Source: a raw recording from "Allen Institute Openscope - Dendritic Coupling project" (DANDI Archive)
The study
The authors image awake, head-fixed mice on a running wheel, at two depths of visual cortex at once. They ask whether coupling between apical dendrites and cell bodies of pyramidal neurons depends on how well visual input matches predictions. Mice were habituated to Gabor-patch sequences and natural movies, whose patterns were violated in later sessions.

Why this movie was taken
It is one excerpt of many recordings, not chosen for what it shows, from a stretch without violations. Male mouse 635489 (Cux2-CreERT2;Camk2a-tTA;Ai93, 146 days old), anteromedial visual area. Layer 2/3 pyramidal neurons express GCaMP6f (brighter when calcium rises with activity). Two-photon; left panel nominally 59 µm deep, aimed at apical dendrites (may include upper somata); right panel 177 µm, aimed at cell bodies. A bright cell can ghost at the same spot in the other panel. Blank screen 0 to 9.9 s, then Gabor sequences to 50.2 s (four 0.3 s images, 0.3 s blank, every 1.5 s). Mean running speed was 1 to 4 cm/s until 12.5 s, then about 0. There are 160 frames, about 0.32 s apart, each averaging three raw frames, so single Gabor images are barely resolved. Data were motion-corrected and denoised by the authors; contrast is fixed, separate for each panel. Scale not recorded; orientation may be rotated or mirrored.

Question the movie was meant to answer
How does calcium signal vary over time and place in each plane, does it relate to the blank screen, Gabor sequences or running, and do the two planes vary together?

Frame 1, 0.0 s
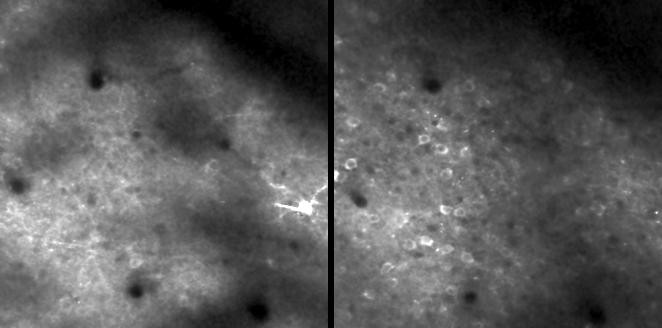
Layer 2/3 pyramidal neurons of the anteromedial visual area are being sampled at two levels of the same tissue. Their apical dendrites branch toward the pial surface, where they probably receive much of their long-range and feedback input, while their cell bodies integrate that input with local and feedforward drive and fire. Spikes open voltage-gated calcium channels and dendritic events add their own calcium entry; GCaMP6f reports both. The experiment asks whether the two compartments rise together, and whether blank screen, Gabor sequences or running matters.

For now the screen is blank and the mouse is walking slowly. The deep plane holds many somata as rings, because the indicator fills cytoplasm and is largely excluded from the nucleus. The shallow plane is mostly a diffuse mesh of fine processes, interrupted by one neuron whose soma and thick dendrites are intensely bright. Its saturated, filled-in soma could mean high calcium, but also strong expression or poor health; only its changes over time can separate these. Dark round gaps recur at similar places in both planes, probably vessels descending through the cortex, and the dark border is probably the shadow of a surface vessel. A single frame gives baseline brightness, not activity.

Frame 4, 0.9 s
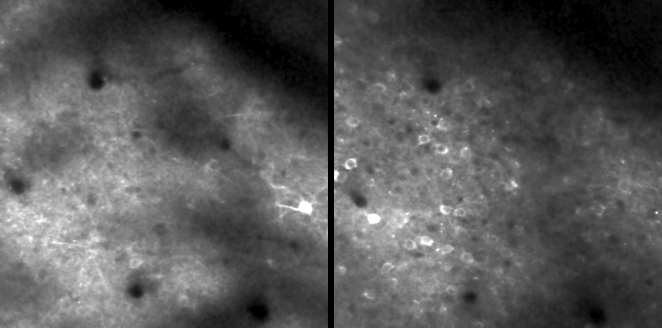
Single neurons are firing independently during the blank screen, so this activity is not driven by Gabors. In the shallow plane, the intensely bright neuron is clearing calcium: its dendrites thin and dim from about 0.3 s, the branch on the vessel-shadow side almost vanishing, while the centre of its soma stays saturated and only the saturated area shrinks. Thin dendrites have more membrane per volume, so their pumps probably empty them faster than the soma, although clipping hides part of the somatic decline. This decay shows that the 0.0 s brightness was at least partly a calcium transient, which weakens the poor-health reading.

Meanwhile in the deep plane, a pyramidal soma beside a vessel goes from a faint ring to a saturated, filled profile within about 0.6 s, the fast rise expected of a spike burst. Smaller profiles nearby flare and fade, and another cell farther off brightens last. A weak patch appears in the shallow mesh exactly over the bursting soma and fades with it, most likely its ghost rather than an apical dendrite. The bright neuron's opposite trend probably belongs to a different cell, so it does not test dendrite–soma coupling.

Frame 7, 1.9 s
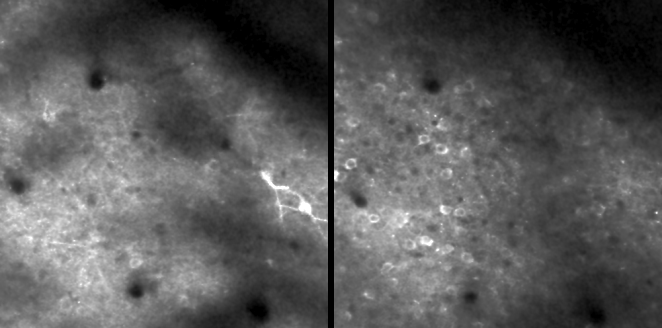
Calcium in the intensely bright shallow cell is now rising branch by branch rather than as one cell-wide event. Between 1.3 and 1.9 s, the thick outlying process and its connecting branches light up, followed by a branch on the opposite side of the soma. Meanwhile the soma's saturated area shrinks and the branch that was brightest at 0.9 s dims. A backpropagating spike burst should raise soma and dendrites almost together, so local dendritic calcium entry is more likely, or slow release from internal stores. That spread over about half a second also leaves the cell's pyramidal identity open; a glial cell with stray expression is possible. The earlier idea of faster clearance from thin dendrites is too simple, since branches differ.

In the deep plane, the soma beside the vessel returns to a ring by 1.6 s, as expected when firing stops and GCaMP6f unbinds calcium. A small branched profile elsewhere in the shallow mesh brightens late, with no clear deep counterpart. The screen is still blank, so this activity is spontaneous or behaviour-related.

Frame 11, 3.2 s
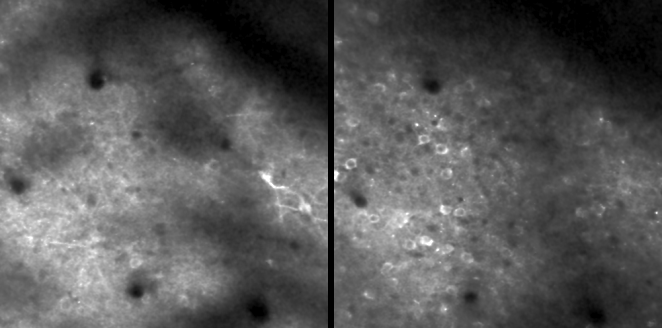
The intensely bright shallow cell is now clearing calcium through most of its visible arbor. From 1.9 to 3.2 s its soma loses saturation until uneven internal structure shows, and the linking branches and the process leaving the soma dim with it. The thick outlying process declines least, though clipping could hide part of its fall. This roughly one-second decay fits calcium being pumped out and buffered while GCaMP6f unbinds. The slow waxing and waning still does not settle whether it is a pyramidal neuron, and it makes permanent calcium overload unlikely.

The small branched shallow profile also fades, by 2.5 s. Deep cells keep their own timing: a compact profile near the vessel shadow flares by 2.5 s and has largely faded by 3.2 s, a ring-shaped soma dims, and the soma that burst at 0.9 s gives a weaker second rise at 2.2 s. At 2.8 s a deep punctum brightens, possibly a dendrite in cross-section, together with two shallow puncta. One lies exactly over it, as a ghost would; the brighter one sits just beside it with no deep signal beneath, so it is probably a real shallow process, perhaps an obliquely ascending part of the same dendrite. With the screen still blank, activity remains sparse.

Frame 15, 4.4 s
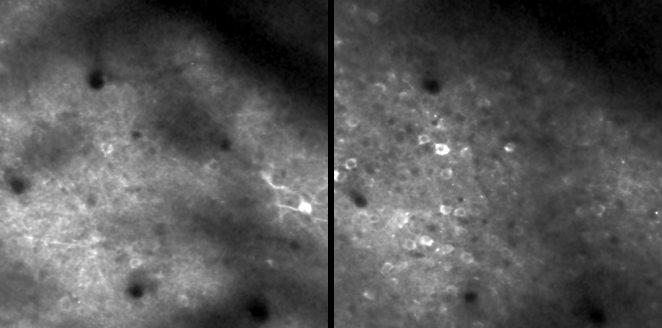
The bright shallow cell is reloading its soma with calcium while its thick outlying process keeps clearing. Between 3.5 and 4.1 s the soma refills to saturation and the linking process brightens with it, yet the outlying process dims steadily through 4.4 s. This reverses the earlier pattern, in which the branches rose as the soma fell, so calcium is probably regulated separately in different parts of the arbor. Alternatively, the outlying process belongs to another cell. The slow somatic climb could reflect sustained firing or store release.

In the deep plane, one soma flares by 3.8 s and stays elevated, while a profile near a vessel brightens briefly at 3.8 s. Another soma jumps to a saturated, thickened ring at 4.4 s, as a spike burst would produce. A matching ring appears simultaneously at the same spot in the shallow plane; its soma-like shape makes it most likely a ghost, not dendritic coupling. With the screen blank, these staggered events remain spontaneous or behaviour-related.

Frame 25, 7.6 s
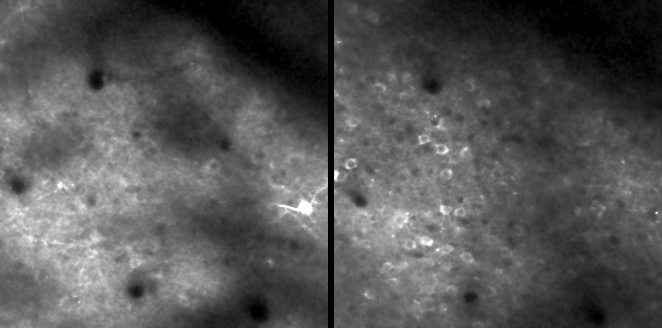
The bright shallow cell is holding high calcium in its soma while individual branches load and empty at different times, which strengthens the case for branch-level regulation. The soma stays saturated, so its true course is hidden, and the adjoining process thickens by 5.4 s and remains bright. The outlying process keeps fading, to a faint trace by 7.6 s. A long, beaded branch flares at 6.0 s and is nearly gone by 6.6 s, then a branch on the opposite side of the soma brightens by 7.6 s. Local dendritic entry or store release could do this, though the beaded branch may belong to another cell.

In the deep plane, the soma that burst at 4.4 s decays to a ring, and its shallow copy has gone by 5.0 s, as a ghost should. One cell near the vessel shadow flares briefly at 5.4 s; another beside a vessel peaks at 6.0 s and rises weakly again at 6.9 s. A small shallow profile brightens at 7.6 s without an obvious deep partner. Before any Gabor, the planes still show no shared rise.

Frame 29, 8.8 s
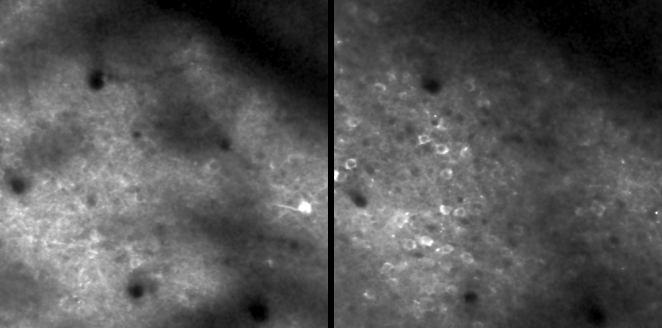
The bright shallow cell is clearing calcium from its visible branches almost in parallel, a more cell-wide pattern than the staggered changes seen earlier. At 7.6 s, branches on several sides of the soma are lit together. By 8.2 s the branch opposite the adjoining process has nearly vanished, the finer ones have faded, and the adjoining process has thinned; decline is slower after that. A shared fall within about a second fits the end of a spike burst that invaded the arbor, with pumps removing calcium as GCaMP6f unbinds. My branch-level account is therefore incomplete: this cell probably has both local and cell-wide events. The soma is still clipped at its centre, but its saturated area shrinks by more than half from 7.6 to 8.8 s, so it is clearing along with its branches.

The small shallow profile stays bright at 7.9 s and fades by 8.2 s, again without a clear deep partner. Most deep somata hold their baseline rings, and no deep cell flares even though the mouse is walking faster again, so this shallow episode is not shared across the imaged population and walking alone does not drive it. The screen remains blank.

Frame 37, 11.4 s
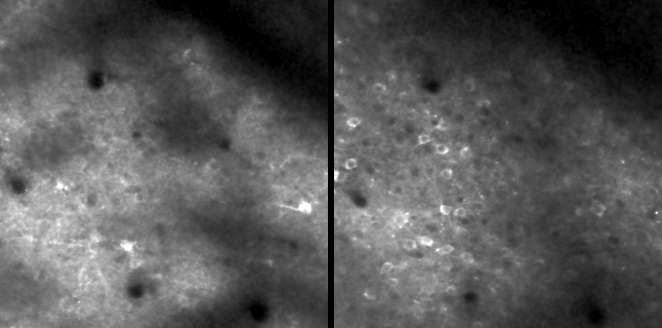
Calcium is rising locally in the shallow plane just after the first Gabor sequence begins at 9.9 s, but one sequence cannot show that vision caused it. A compact spot near a vessel starts to brighten at 10.4 s and grows by 11.4 s into a saturated cluster with short, irregular spurs. A smaller cluster beside another vessel follows from 11.0 s; it sits where the small shallow profile flared at 7.6 s, so it was already active with the screen blank. Their knotted shape suggests branching apical dendrites, with calcium from backpropagating spikes or local dendritic events, though small somata or glial processes are possible. The larger cluster's roughly one-second climb implies sustained entry or summed responses. Neither has an obvious flaring partner in the deep plane, but an apical dendrite's soma need not lie directly beneath it.

A deep soma elsewhere brightens at 10.4 s and begins to fade by 11.4 s. The bright shallow cell's soma comes partly out of saturation by 10.7 s, then starts to refill by 11.4 s, so it is still cycling rather than locked at high calcium. A short, curved shallow process also brightens at 11.0 s. Most of the population stays near baseline, so there is no plane-wide response, and the mouse is still walking slowly.

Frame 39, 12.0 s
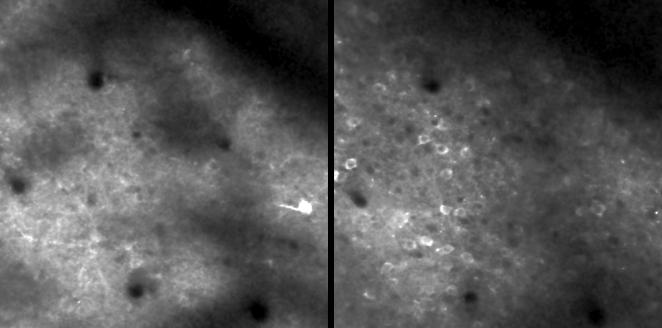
The two shallow clusters are clearing calcium almost together: both fall sharply by 11.7 s and are close to the surrounding mesh by 12.0 s. Such a shared fall could reflect branches of one neuron or a common input ending, but the smaller cluster flared alone at 7.6 s, so separate cells overlapping in time are more likely. The larger cluster's roughly one-second climb followed by such quick loss suggests calcium entry continued until near the peak, then stopped, leaving small compartments to be emptied by pumps; clipping and denoising blur the exact shape. Neither cluster relights by 12.0 s, at about the same phase of the second Gabor sequence as the first onset, so a fixed response to each sequence gains no support yet.

Another short shallow process flares at 11.7 s and is fading by 12.0 s. Meanwhile the bright shallow cell reloads its soma and adjoining process together, as it also did before any Gabor, consistent with spiking that invades the dendrite. In the deep plane, one soma dims and most rings hold, so the planes still show no shared change.

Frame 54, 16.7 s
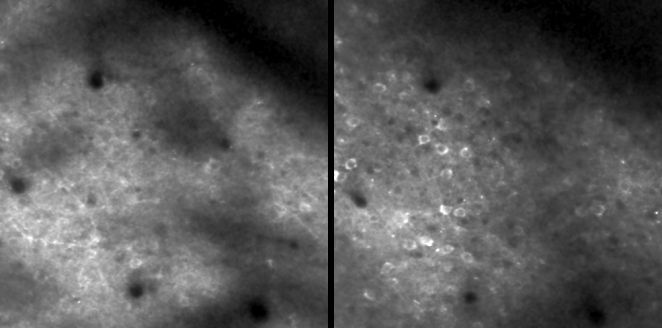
The bright shallow cell is finally unloading its calcium, just as the mouse comes to rest. Its soma drops out of saturation from 12.3 s, falls steeply by 13.6 s, then declines slowly until it barely stands out from the mesh by 16.7 s; the adjoining process fades with it. This outlasts the decay expected of GCaMP6f after a single burst, so firing probably tapered off or calcium cleared slowly. Strong expression or lasting overload therefore cannot explain most of the earlier brightness. Reduced arousal after running is a plausible cause, but the soma also dipped at 3.2 and 10.7 s while the mouse was walking, and one coincidence cannot establish it. The continuing Gabor sequences clearly do not sustain this cell's activity.

A short shallow process flares at 13.3 s and is gone by 14.5 s. From 15.8 to 16.4 s a thin oblique dendrite passing just beneath the soma brightens along the course of the beaded branch seen at 6.0 s. It does so while the soma dims, so the branch is probably another neuron's dendrite, or one driven separately. Most deep somata hold their rings, so this decline is not shared across depth.

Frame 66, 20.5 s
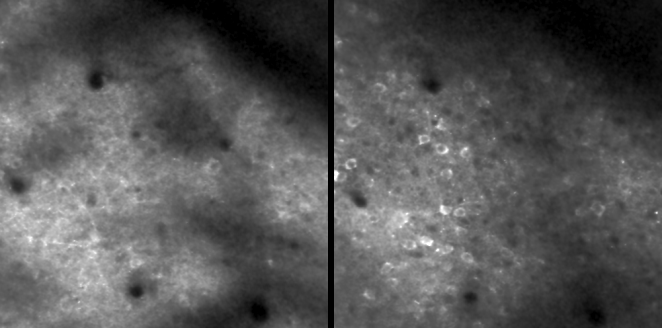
A second neuron or dendritic cluster beside the formerly bright shallow soma fires off a brief calcium transient. It sits near baseline at 17.4 s, is saturated with short spurs by 17.7 to 18.0 s, has lost most of its signal by 18.9 s and nearly rejoins the mesh by 19.2 s. Such a fast rise and roughly one-second decay fit a short spike burst invading nearby branches, or a local dendritic event, followed by extrusion. The neighbouring soma brightens slightly and only at 17.7 s, showing a ring with a darker centre, then resumes its fade. Shared input or light spread from the cluster could explain this; the very different size and duration suggest two cells.

The flare falls within the Gabor sequence starting near 17.4 s, and the cluster does not relight after the next one begins near 18.9 s. Two deep somata do flare then, with a weak shallow mark over one of them that is probably its ghost. Different cells responding to different sequences gives no support for a reliable visual response. The mouse is still, so running is not required either. No deep soma flares beneath the cluster; a partner displaced sideways or outside the plane remains possible.

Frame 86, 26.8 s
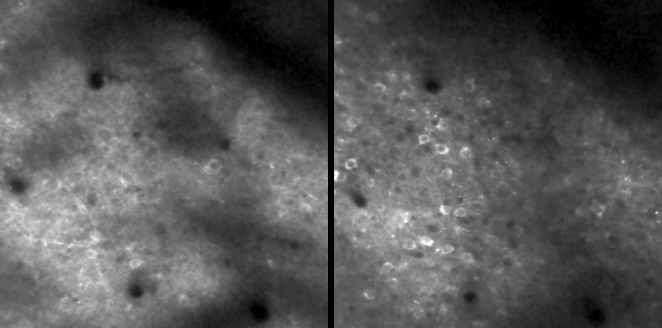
Two brief calcium events arise close together against a largely quiet population, one in each plane but at different places. The formerly bright shallow soma leads: it rises at 24.0 s with thin processes on either side and stays up until 24.6 s, so it can still fire with its dendrites after its long unloading and with the mouse at rest. A short, oblique process beside a ring-shaped deep soma starts at 24.3 s and is saturated at 24.6 s. Both were near baseline at 23.7 s and are nearly so by 25.9 s, so each fits a short spike burst or local dendritic event that is quickly cleared. The neighbouring deep ring does not visibly rise, so the process probably belongs to another cell.

A shallow mark of the same shape directly at the deep flare's position is most likely its ghost. The shallow soma has no deep match, so near-coincidence alone cannot show coupling. Both events fall in the second half of one Gabor sequence, but other sampled sequences give no comparable flare. Most deep rings hold, with one cell fading slowly, so the Gabors evoke no visible population-wide response.

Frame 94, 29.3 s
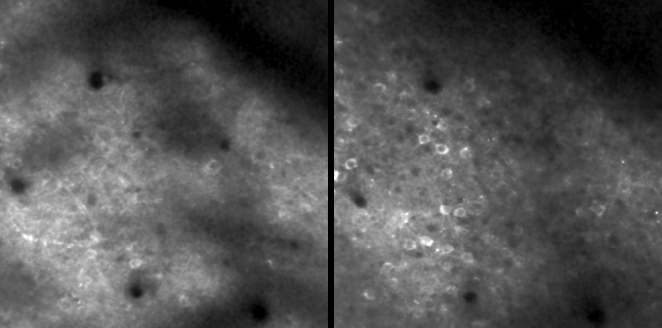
Separate neuronal compartments are taking turns with brief calcium events while most deep somata keep their baseline rings. In the deep plane, a process cut off by the field edge saturates at 27.1 s and has largely cleared by 27.8 s. A small punctum far from it brightens at the same moment, probably a dendrite in cross-section. The knotted shallow cluster that flared at 18.0 s then lights again by 27.8 s, is fading at 28.4 s and is back in the mesh by 29.0 s. This suits a short spike burst invading apical branches or a local dendritic event. No deep soma flares strongly with it, although its parent could lie elsewhere. Its two flares fall at different points of the Gabor cycle, early at 17.7 s but at the very end of a sequence at 27.8 s, so it is not locked to sequence onset.

Along a thin, straight shallow process, one spot brightens at 27.8 to 28.1 s and a neighbouring stretch at 29.3 s. If this is one dendrite, calcium is entering segment by segment. However, the outer stretch runs at a different angle and flared by itself at 11.7 and near 15 s, so overlapping fibres are at least as likely.

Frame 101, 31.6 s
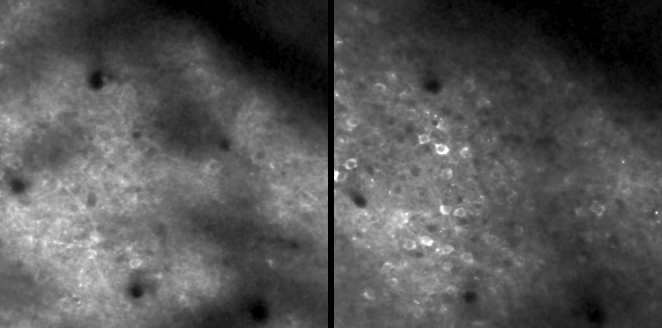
Two deep-plane neurons fire one after the other, while their neighbours and the shallow mesh stay near baseline. A small, irregular profile, probably a soma with part of a dendrite, is saturated at 30.9 s and almost back to its faint outline by 31.2 s, which suggests only a few spikes. The ring-shaped soma that burst at 4.4 s, with the screen blank, then jumps to a thick, saturated ring at 31.2 s. By 31.6 s it has thinned but remains above baseline, so a stronger burst probably loaded more calcium, still being pumped out as GCaMP6f unbinds. Its dark centre persists, as expected of a nucleus with little indicator.

In the shallow plane, the bright stretch on the thin process is gone by 30.0 s. A very faint mark appears over the bursting ring, much weaker than the copy at 4.4 s although the deep burst looks as strong. A fixed ghost should scale with its source, so the earlier copy may not have been ghost alone, but clipping and denoising make this uncertain. The ring's burst follows the sequence starting near 30.9 s, but the one starting near 29.4 s evoked no such rise and this cell also fired without Gabors. The resting mouse makes running an unlikely trigger.

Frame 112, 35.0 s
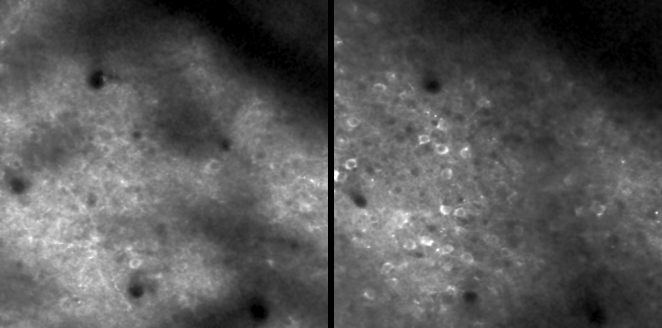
Fine dendrites of the shallow plane are loading calcium in separate, brief episodes, mostly near one edge. At 32.2 to 32.5 s an oblique process and several nearby spots light up; the process has faded by 32.8 s and the last spots by 33.4 s. The spots lie where the knotted cluster flared at 27.8 s, and the process follows the oblique dendrite seen at 16.4 s. At 35.0 s another group appears: a streak of bright spots and a separate patch, with fainter lines elsewhere in the plane. Such scattered, near-simultaneous signals could be tufts invaded by backpropagating spikes, or dendrites sharing input; a brief shift in focus could add some of the faint lines. The changing pattern suggests different branches, perhaps different cells, are involved each time.

In the deep plane, the ring-shaped soma that burst at 31.2 s keeps clearing calcium and is close to its neighbours' brightness by 35.0 s. Two other deep cells flare at 34.7 s and are back near baseline by 35.0 s, just as the shallow group lights. That near-match could reflect shared drive, but none lies beneath the shallow group. Both shallow episodes come late in a Gabor cycle, but the cycle between them evokes none, so visual timing remains unproven; the mouse is still.

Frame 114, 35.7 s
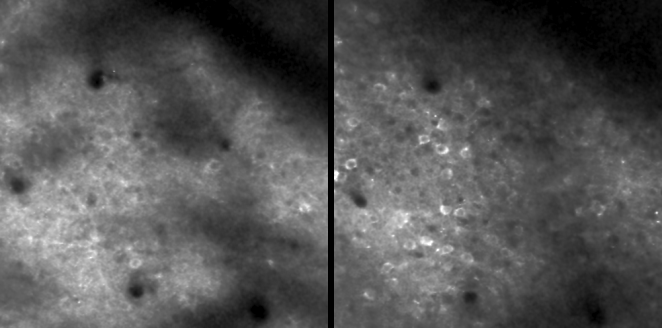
Dendritic calcium is passing from one set of fine shallow processes to a neighbouring cell body, rather than filling the whole local group at once. The streak of spots and the separate patch that lit at 35.0 s persist at 35.3 s but are almost gone by 35.7 s. Meanwhile the compact profile between them, already slightly bright, rises modestly. It lies exactly where the intensely bright soma was at the start, so this is most likely that cell reloading weakly after its long unloading. Such opposite trends argue against one burst invading all these branches equally; probably the soma and the fine processes belong to separate neurons, or to separately driven parts of one cell. The thin branches' quick loss fits pumps emptying small volumes as GCaMP6f unbinds, although the surrounding mesh also softens, so a small focus shift could exaggerate it.

The soma's rise straddles the sequence starting near 35.4 s and had begun before it, so one coincidence cannot establish a visual response. The mouse is at rest, so this cell does not need running to reload. Deep somata hold their rings with no matching flare, so the planes again change independently.

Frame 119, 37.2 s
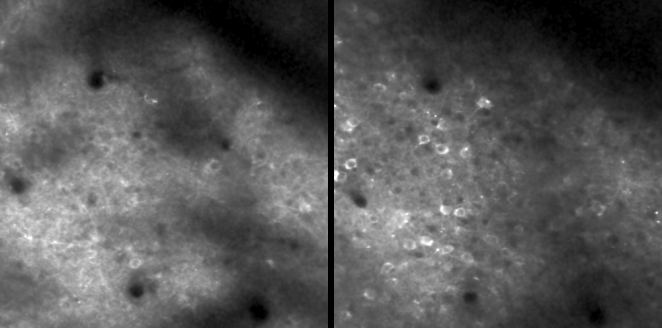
Several deep-plane neurons have just fired together, the most coordinated deep onset since the first seconds. All hold faint outlines through 36.9 s. By 37.2 s a soma beside a fine oblique process is a bright, irregular profile, the small irregular profile that fired at 30.9 s is bright again, and two further profiles at the field edge rise with them, the abrupt change expected of spike bursts.

In the shallow plane, a short curved process brightens at the position of the first soma, with a hint of signal there at 36.9 s. Its timing suits calcium reaching an apical branch, but the exact overlap makes a ghost at least as likely; its fragmentary shape does not settle this. Meanwhile the formerly bright shallow soma stays raised at 36.0 s, sinks toward the mesh by 36.9 s as extrusion outpaces entry, then turns up slightly at 37.2 s with the deep cells.

The shared onset comes just after the sequence starting near 36.9 s, although the previous sequence evoked none. Shared visual drive is therefore possible but unproven; a common change in arousal would look the same. The resting mouse makes running an unlikely trigger, and most other rings hold.

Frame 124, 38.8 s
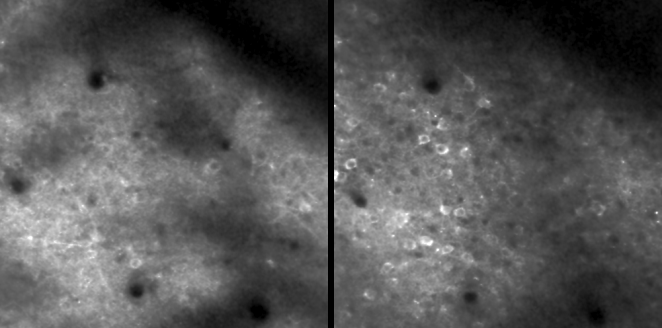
The irregular deep soma is unloading calcium after sustained firing. It stays near its peak until 37.9 s, drops steeply by 38.2 s and then fades slowly, so spikes probably continued for over half a second before pumps and GCaMP6f unbinding took over. The short curved shallow signal at the same position persists through 37.9 s and vanishes with the soma's steep fall. This close tracking favours a ghost, although a coupled apical branch is not excluded. The small profile that fired with it fades sooner, so cells shared an onset but not a duration.

Further deep cells and shallow processes brighten at 37.5 to 37.9 s, so for about a second both planes are more active than usual. The formerly bright shallow soma joins this episode, staying raised from 37.2 to 38.2 s and fading by 38.8 s, while fine oblique processes nearby remain visible. Several cells rising together points to shared input or arousal rather than coupling within one neuron.

A neighbouring deep soma then brightens faintly from 38.5 s, together with a thin process leading away from it. This suggests spikes invading a dendrite lying in the plane, a within-cell link that does not test coupling across depth. It follows the sequence starting near 38.4 s, but one match proves little.

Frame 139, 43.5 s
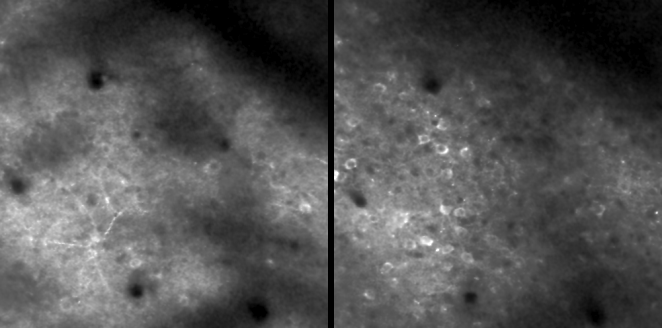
Calcium floods two separate sets of shallow dendrites in turn. The formerly bright soma flares first, at 39.4 s. A long oblique dendrite passing beside it is then lit by 39.8 s, peaks saturated at 40.1 s and is mostly cleared by 41.0 s, so a backpropagating burst or a regenerative dendritic event is more likely than one local synaptic input. The soma stays only moderately raised meanwhile and its flare leads the dendrite's, so the two may be different neurons. The dendrite relights weakly at 42.3 s with no new somatic rise, which fits that.

A different neuron then fires across its whole visible arbor. Far from the first, beside a vessel, a small soma and straight dendrites radiating from it brighten at 41.3 s, peak at 41.7 s and are nearly back to baseline by 42.3 s, as expected when spikes invade all branches. At 43.5 s a beaded branch beside this soma lights while the soma stays at baseline, so it is either a local dendritic event or another cell's process.

The mouse is at rest, so none of this requires running. The radiating cell's flare starts about when a sequence begins, near 41.4 s, but it did not answer the neighbouring sequences, so visual drive remains unproven. The deep soma's process fades by 39.8 s, and most rings hold without a matching flare.

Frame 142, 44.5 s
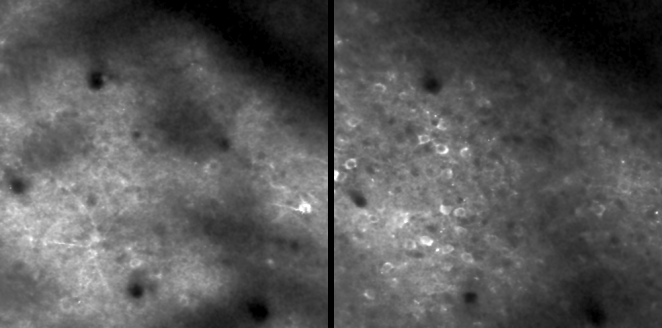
The formerly bright shallow cell is firing again, and its calcium rises in cell body and dendrite together. The soma and the adjoining thin process running into it stay modest through 43.9 s, strengthen slightly at 44.2 s and are partly saturated by 44.5 s, with short spurs around the soma. A spike burst invading the dendrite is the simplest cause, although a strong dendritic event could also do this. The soma's partly dark centre, expected of a nucleus with little indicator, argues against the lasting filled-in brightness of a damaged cell and suits a neuron in upper layer 2/3. This is coupling within one plane, not across depth: no deep soma flares with it.

The rise starts before the sequence due near 44.4 s, so that onset did not trigger its beginning, though the larger jump follows it. Elsewhere, the beaded branch beside the radiating neuron empties by 44.2 s, while that neuron's soma stays at baseline and its straight process keeps its usual faint outline, so the branch's event was confined. Deep rings mostly hold.

